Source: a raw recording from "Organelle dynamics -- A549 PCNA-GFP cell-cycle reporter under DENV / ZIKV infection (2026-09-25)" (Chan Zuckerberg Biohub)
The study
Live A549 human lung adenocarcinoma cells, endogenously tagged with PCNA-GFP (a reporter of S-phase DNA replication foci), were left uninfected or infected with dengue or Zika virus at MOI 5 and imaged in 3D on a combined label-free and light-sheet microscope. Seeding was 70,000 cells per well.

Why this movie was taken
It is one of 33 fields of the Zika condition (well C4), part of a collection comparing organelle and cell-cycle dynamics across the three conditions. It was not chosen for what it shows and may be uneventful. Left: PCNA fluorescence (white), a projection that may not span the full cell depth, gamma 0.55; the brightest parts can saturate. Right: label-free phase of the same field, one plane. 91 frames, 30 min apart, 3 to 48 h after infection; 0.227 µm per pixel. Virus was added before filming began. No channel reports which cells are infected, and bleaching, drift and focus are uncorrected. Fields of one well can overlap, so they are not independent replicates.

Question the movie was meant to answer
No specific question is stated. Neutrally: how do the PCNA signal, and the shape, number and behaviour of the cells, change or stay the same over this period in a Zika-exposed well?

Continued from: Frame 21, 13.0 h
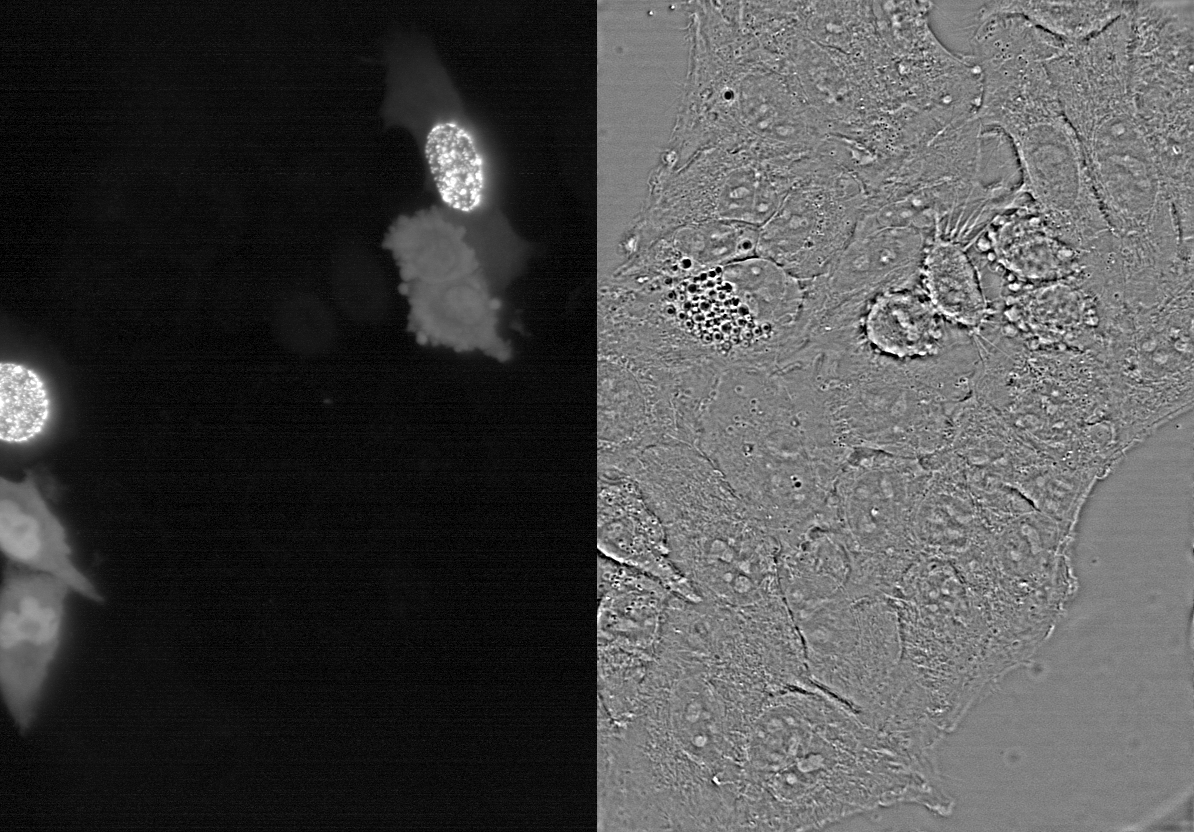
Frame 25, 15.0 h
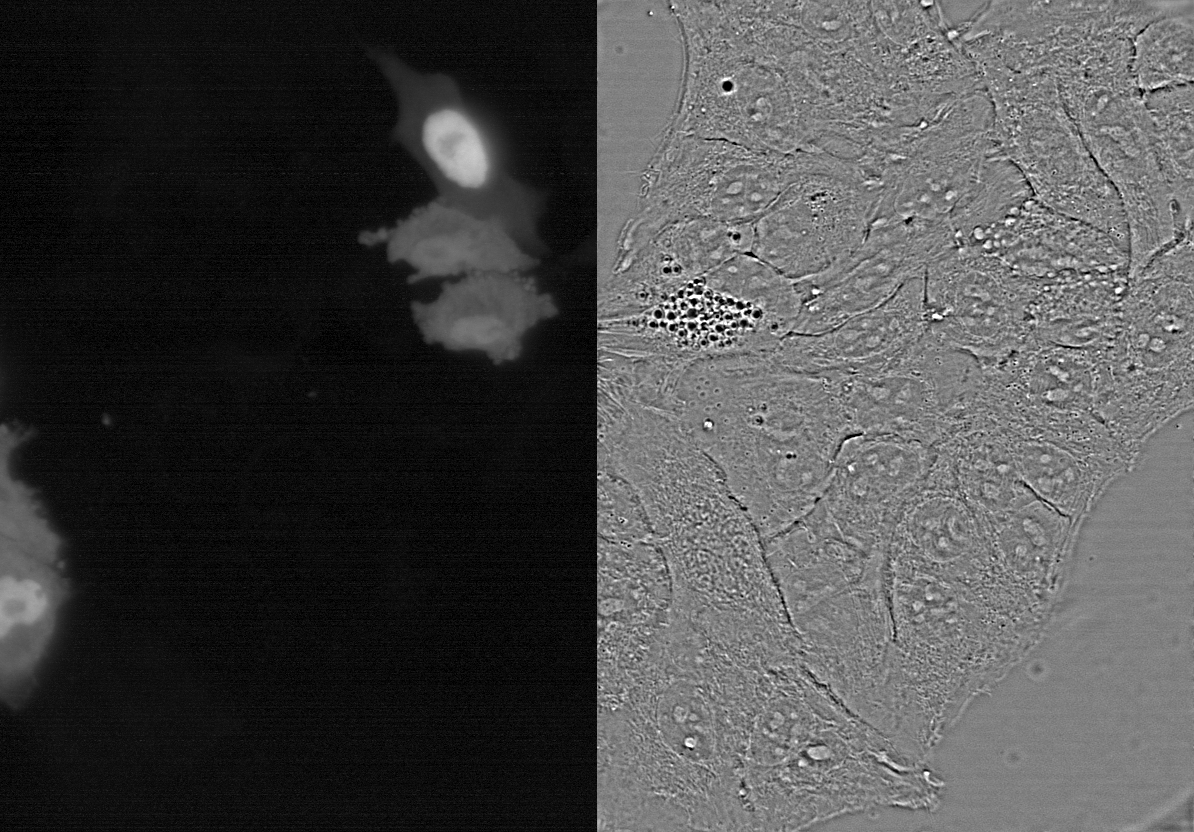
The upper partner finishes replicating its DNA, giving the first S phase followed from start to end. Its coarse PCNA foci persist at 13.5 h, thin to a few spots over a diffuse nucleus by 14.0 h, and are gone by 14.5 h, with PCNA remaining smooth apart from a nucleolus at 15.0 h. S phase therefore lasted about 9 to 10 h, and the cell is now in G2. The left-edge nucleus still has abundant foci at 14.5 h, at least 11.5 h after the movie began, before it leaves the field; its longer S phase could be ordinary variation or stress, and its infection status is unknown.

The newest labelled daughters spread and separate, but PCNA remains largely cytoplasmic, with faint nuclear outlines. The two blebbed neighbours flatten by 13.5 h, as expected after division. The lower-left daughter still in view has a lobed, focus-free nucleus 7.5 h after division, consistent with G1.

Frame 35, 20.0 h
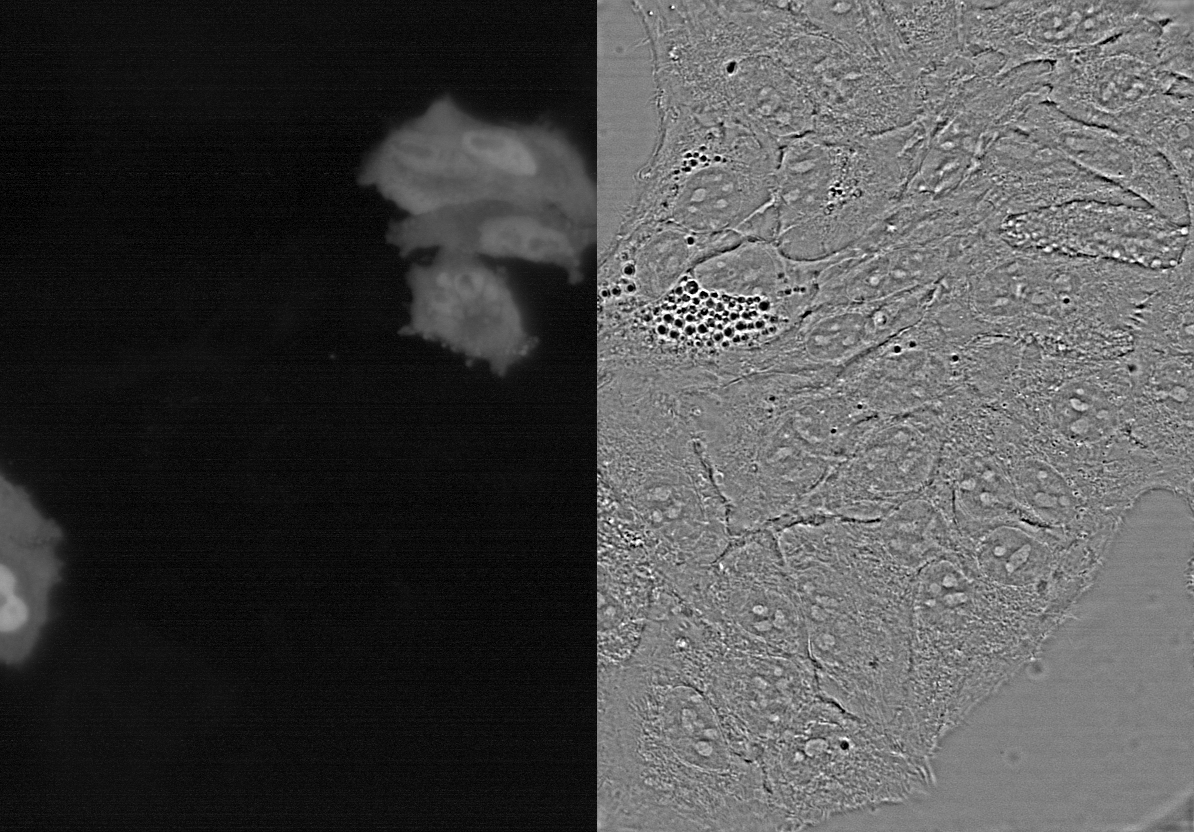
The upper partner completes mitosis, so one cell has now been followed from S-phase entry to division in about 11 h. It is a smooth, PCNA-filled sphere at 15.5 h, as expected after envelope breakdown, then a two-lobed body at 16.0 h, with two spreading daughters by 16.5 h. Rounding follows loss of foci by at most about 1.5 h, a third apparently short G2, perhaps typical of these cells or reflecting undetected late foci. An unlabelled cell in the lower island is caught in anaphase at 15.5 h: two parallel chromosome plates stand apart inside a drawn-in, tapered body, and two flat cells with nuclei occupy the place by 16.5 h. This is direct evidence that a cell without PCNA label segregates its chromosomes.

All four daughters of the original upper pair now show modest nuclear PCNA without clear foci, fitting G1. Recovery is uneven: the lowest has several rounded nuclear lobes or fragments from 17.5 h, perhaps a misshapen nucleus or micronuclei after faulty segregation. The lower-left daughter strengthens its nuclear PCNA within a lobed nucleus, without resolvable foci.

The vesicle-rich cell's cluster of dark bodies grows, and smaller clusters appear in two cells above it. Lipid droplets or vacuoles remain possible, with no proof of Zika's involvement. The sheet otherwise stays intact.

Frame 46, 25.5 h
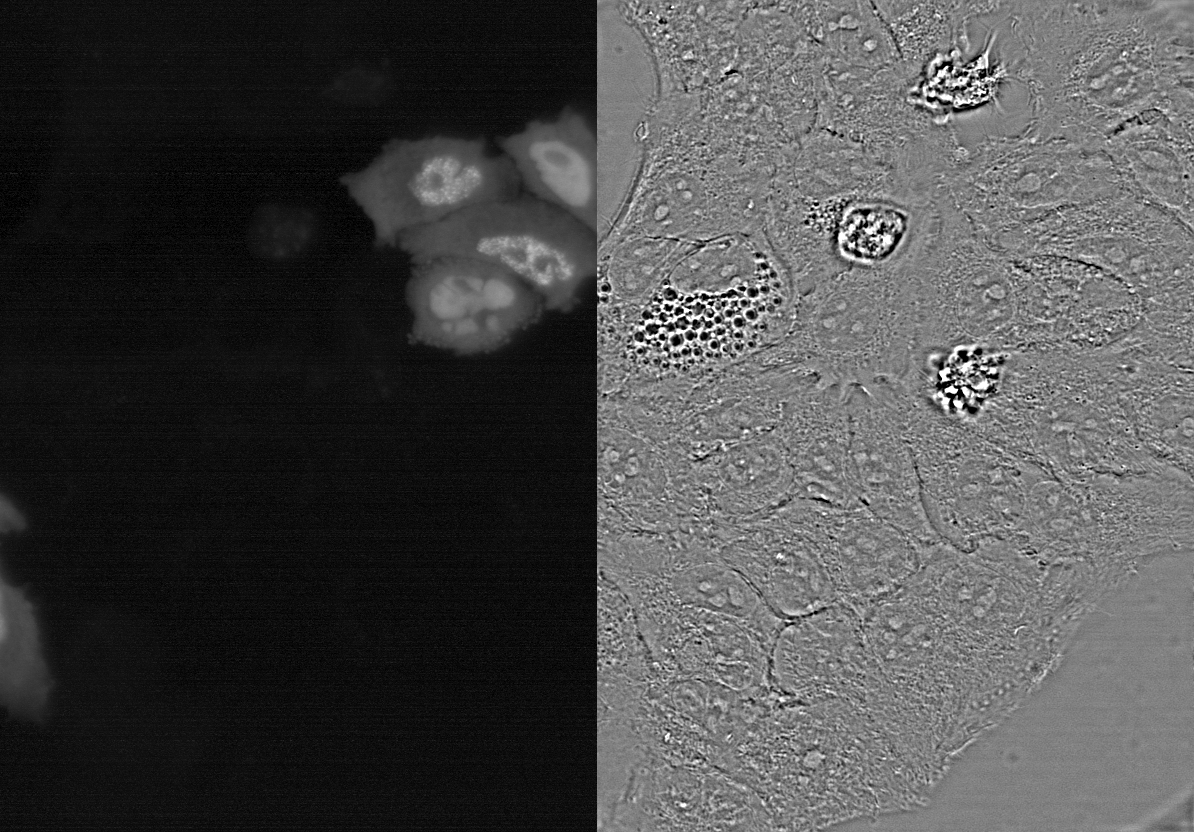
Cell death now appears beside continued cycling. Three unlabelled cells contract into compact, blebbed or refractile bodies: the first blebs by 21.0 h and is a persistent sphere by 23.0 h, another blebs at the top by 23.5 h and shrinks, and a third follows below by 24.5 h. Unlike the earlier transient roundings, none respreads by 25.5 h, so apoptosis is likely. In other work A549 cells infected at high multiplicity were apoptotic at 48 h, while innate sensing protected wild-type cells at low dose [PMC7349056]; deaths by 21 to 25 h are therefore early for Zika, and no marker links them to infection. Other cells round with retraction fibres yet flatten again, perhaps dividing.

Two daughters of the original upper pair enter S phase: the middle one, born from the lower cell, loads PCNA into fine foci by 24.5 h, denser at 25.5 h, and the upper-left one, born from the upper cell, by 25.5 h. G1 thus lasted about 12 h in the first and 9.5 h in the second. The upper-right daughter stays focus-free. The lowest daughter concentrates PCNA in all its separate lobes, suggesting import-competent envelopes around a fragmented nucleus, without replication foci.

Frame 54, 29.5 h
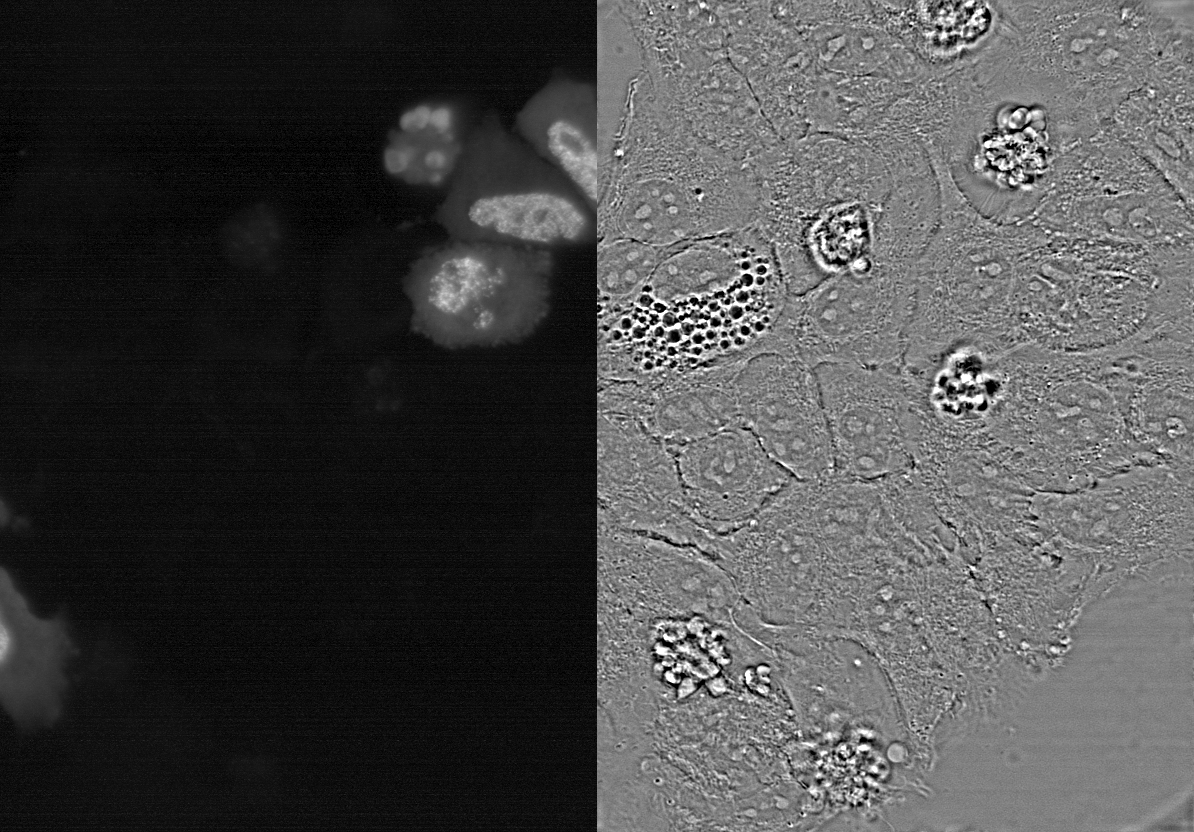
A labelled cell now dies in the middle of S phase. The upper-left daughter carries replication foci at 25.5 h, but by 28.0 h its nucleus is folded and its margins drawn in. By 29.0 h the cell blebs around a wrinkled nucleus, and by 29.5 h PCNA sits in separate bright globules within a shrunken, round body. That sequence fits apoptosis with nuclear fragmentation; replication stress or Zika could be the trigger, but neither is shown.

The other labelled daughters keep cycling. Its sister, the upper-right one, loads PCNA into foci by 27.5 h, about 11.5 h after birth, and the middle one stays in S phase. The lowest daughter forms foci between 28.5 and 29.0 h in its main nuclear mass and also in a separate small fragment, so its misshapen nucleus does not prevent S-phase entry, though its G1 of about 16 h is the longest here, and the fragment probably contains replicating DNA.

Two more unlabelled cells in the lower island bleb, by 26.0 and 29.0 h, without respreading. The three earlier contracted bodies also persist, supporting death. Losses are accumulating, though most of the sheet remains flat.

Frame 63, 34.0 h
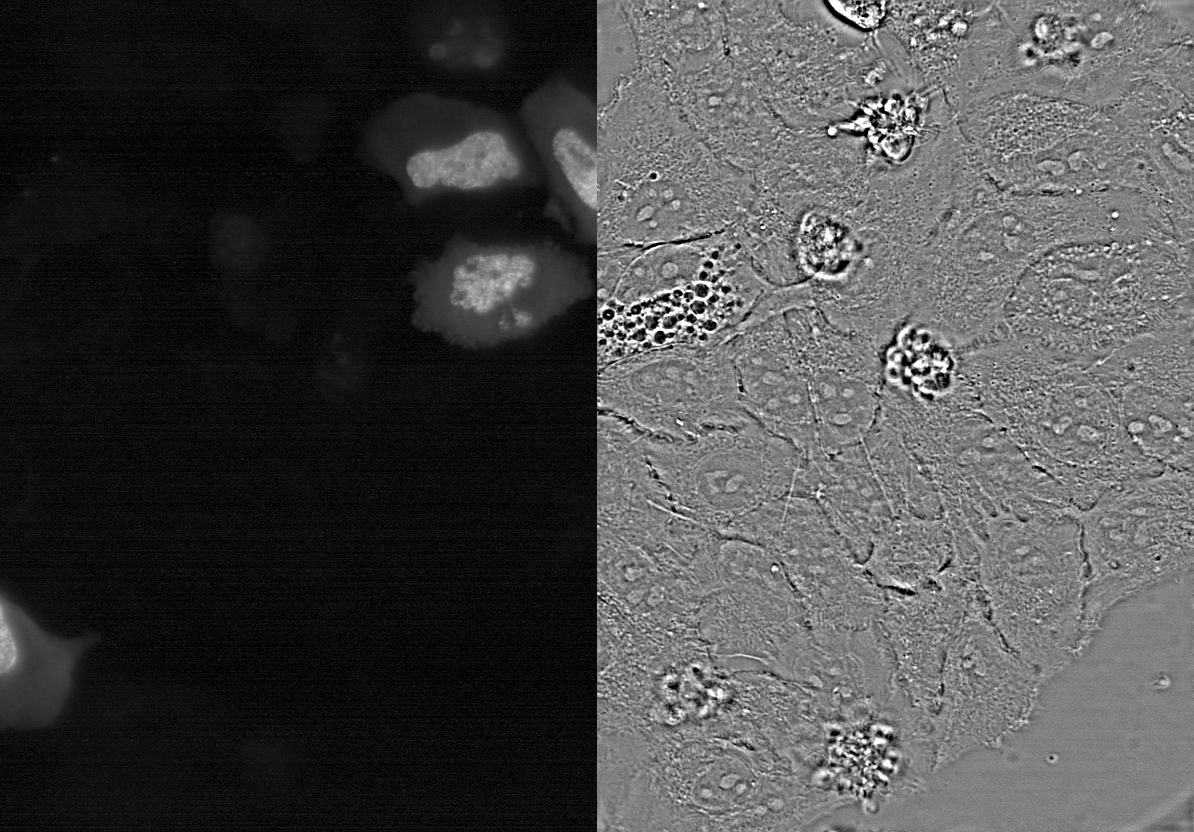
The dying S-phase daughter passes from apoptotic fragmentation to what is probably secondary necrosis. Its PCNA stays in bright globules through 31.0 h; by 32.0 h a pale, swollen body accompanies them, then the signal fades to dim spots by 34.0 h as its high-contrast blebs become flatter remnants. Membrane rupture and leakage of PCNA would explain this, though moving out of focus could add to the fading. A blebbed body in the lower island, compact at 31.0 h, collapses similarly by 32.0 h, whereas other dead cells stay compact. New deaths follow in the upper island: a cell that was flat and granular at 31.0 h is covered in blebs on retraction fibres by 31.5 h and does not respread, and another blebbed body appears at the top edge by 33.0 h.

The surviving labelled daughters keep replicating. The middle daughter retains mottled PCNA about 9.5 h after S-phase entry, already matching the whole S phase of the upper cell of the original pair. The upper-right daughter shows rim and perinucleolar labelling, consistent with mid S. The lowest keeps clumped foci in its main nucleus and fragments, so its abnormal nuclear shape has not stopped replication. None of these outcomes reveals infection status.

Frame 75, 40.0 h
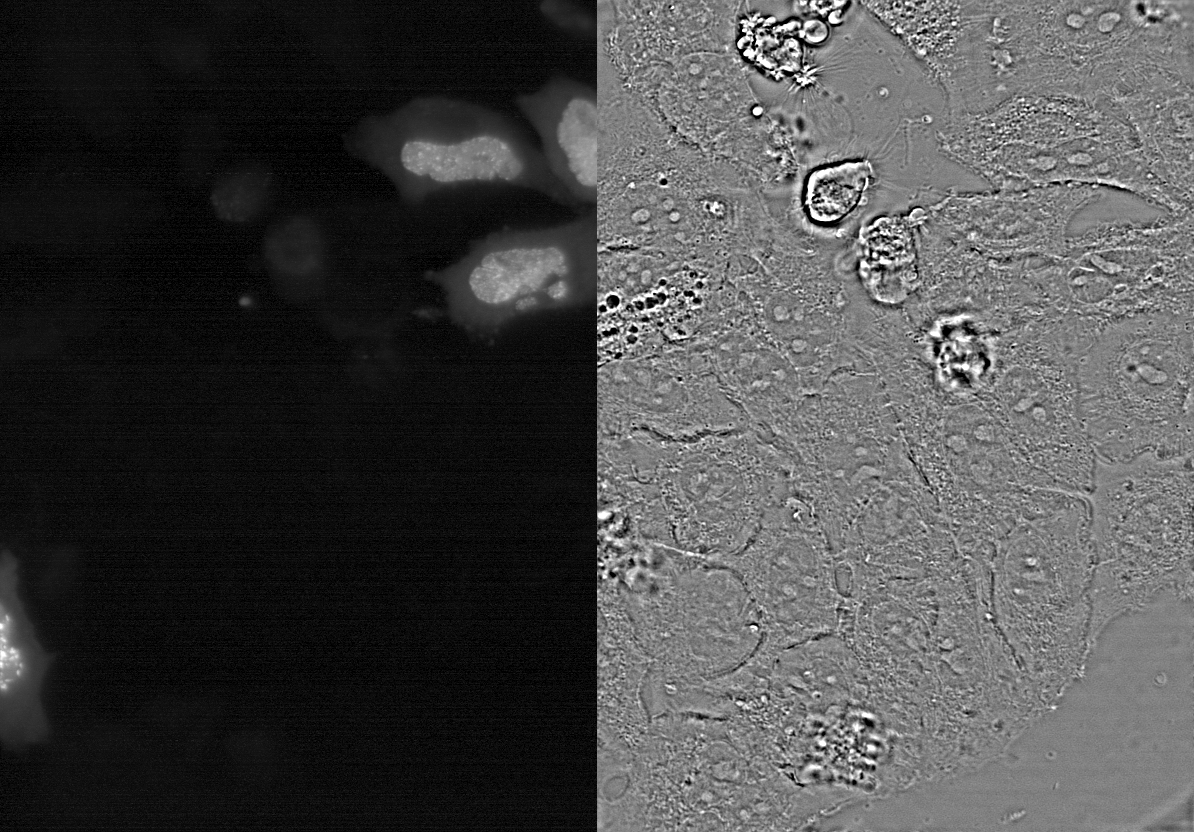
Death in the upper island now tears the sheet. Near the older blebbed bodies, another cell draws in by 37.0 h on long retraction fibres and is still a compact granular body at 40.0 h, so it is probably dying. Bare substrate opens behind it and persists, suggesting that neighbours have not closed the gap. The dead S-phase daughter's dim PCNA remnants fade from view.

Division goes on alongside. The vesicle-rich cell draws in at 36.5 h and splits by 37.0 h, and by 38.0 h two nuclei on either side of a new boundary share its dark bodies, so a heavy load of them does not prevent mitosis. By 40.0 h the bodies are fewer. Elsewhere a cell near the right side is round at 36.0 h, and a round pair at 38.0 h is gone by 39.0 h, perhaps respread after mitosis.

The three surviving labelled daughters have diverged. The upper-right one loses distinct foci from about 38.0 to 39.0 h, some 11 h after S-phase entry, probably entering G2. The middle daughter keeps small foci about 15.5 h after entry, so its replication is slow or stalled. The lowest daughter's coarse clumps soften to finer mottling while its fragments persist; exit from S is not clear. At the left edge, probably the lower-left daughter gathers PCNA into large bright foci by 39.0 to 40.0 h, fitting late S. Slow replication could reflect Zika, DNA damage, phototoxicity or ordinary variation.

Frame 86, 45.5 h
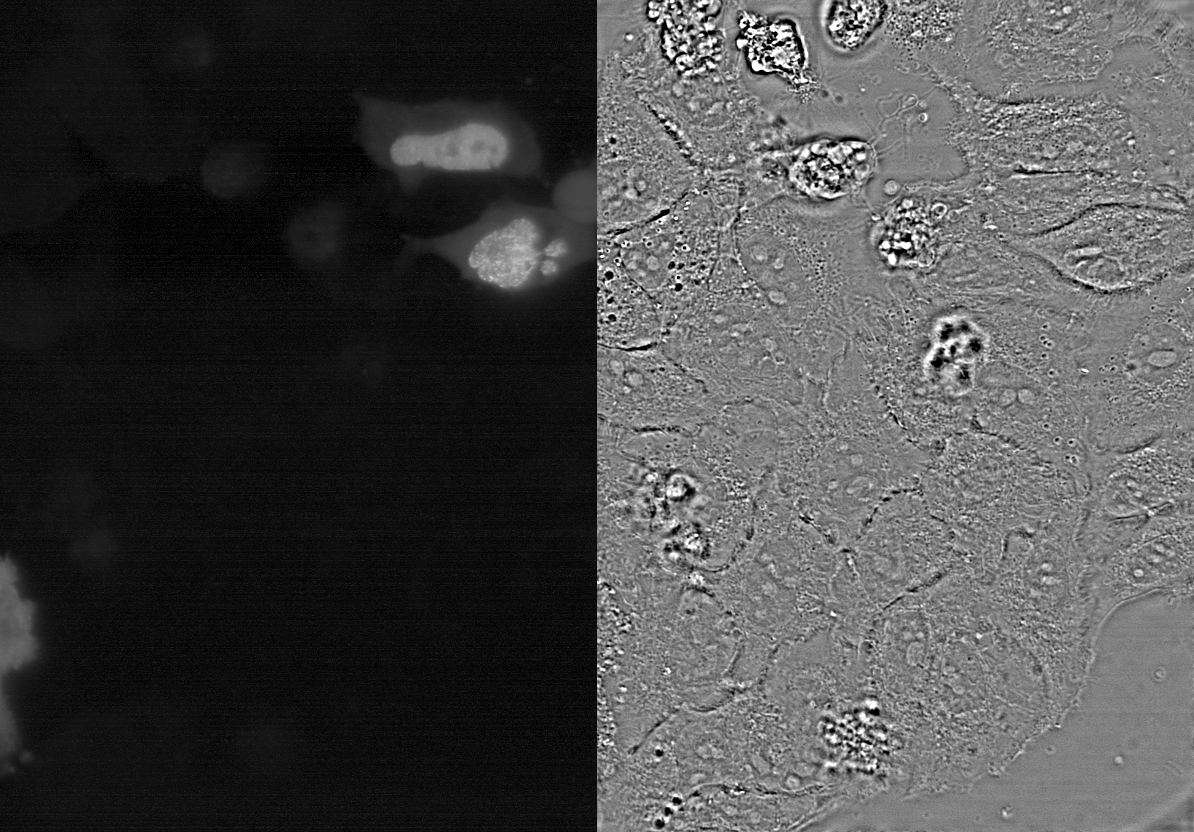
Slow replication resolves in some labelled daughters but not all. The middle daughter thins its PCNA foci by 42.0 h and is smooth outside its nucleoli by 43.0 h, so it was slowed rather than permanently stalled: S phase took about 18 h, roughly twice the upper cell's. It remains unrounded at 45.5 h, a longer G2 than the earlier 1.5 h. The upper-right daughter, smooth since about 39 h, rounds by 44.0 h with PCNA spread throughout, fitting mitosis, and is still a sphere at 45.5 h; earlier labelled cells stayed round for no more than about 1 h, so it may be delayed in mitosis or failing. The lowest keeps replicating about 17 h after entry, with foci sharpening in its main nucleus and fragments by 45.5 h.

The left-edge cell loses its large foci by 41.0 h, supporting late S, rounds with dispersed PCNA at 44.0 h and becomes two ruffled bodies by 44.5 to 45.5 h, so it has probably divided after a G2 of about 3 h.

Among unlabelled cells, one near the free margin rounds at 41.0 h and flattens by 42.0 h, probably dividing. The vesicle-rich cell's daughters lose most of their dark bodies. The compact cell beside the gap blebs by 42.0 h, supporting death, and new blebbed bodies appear at the top by 44.5 and 45.5 h. The gap stays open. Infection status remains unknown.

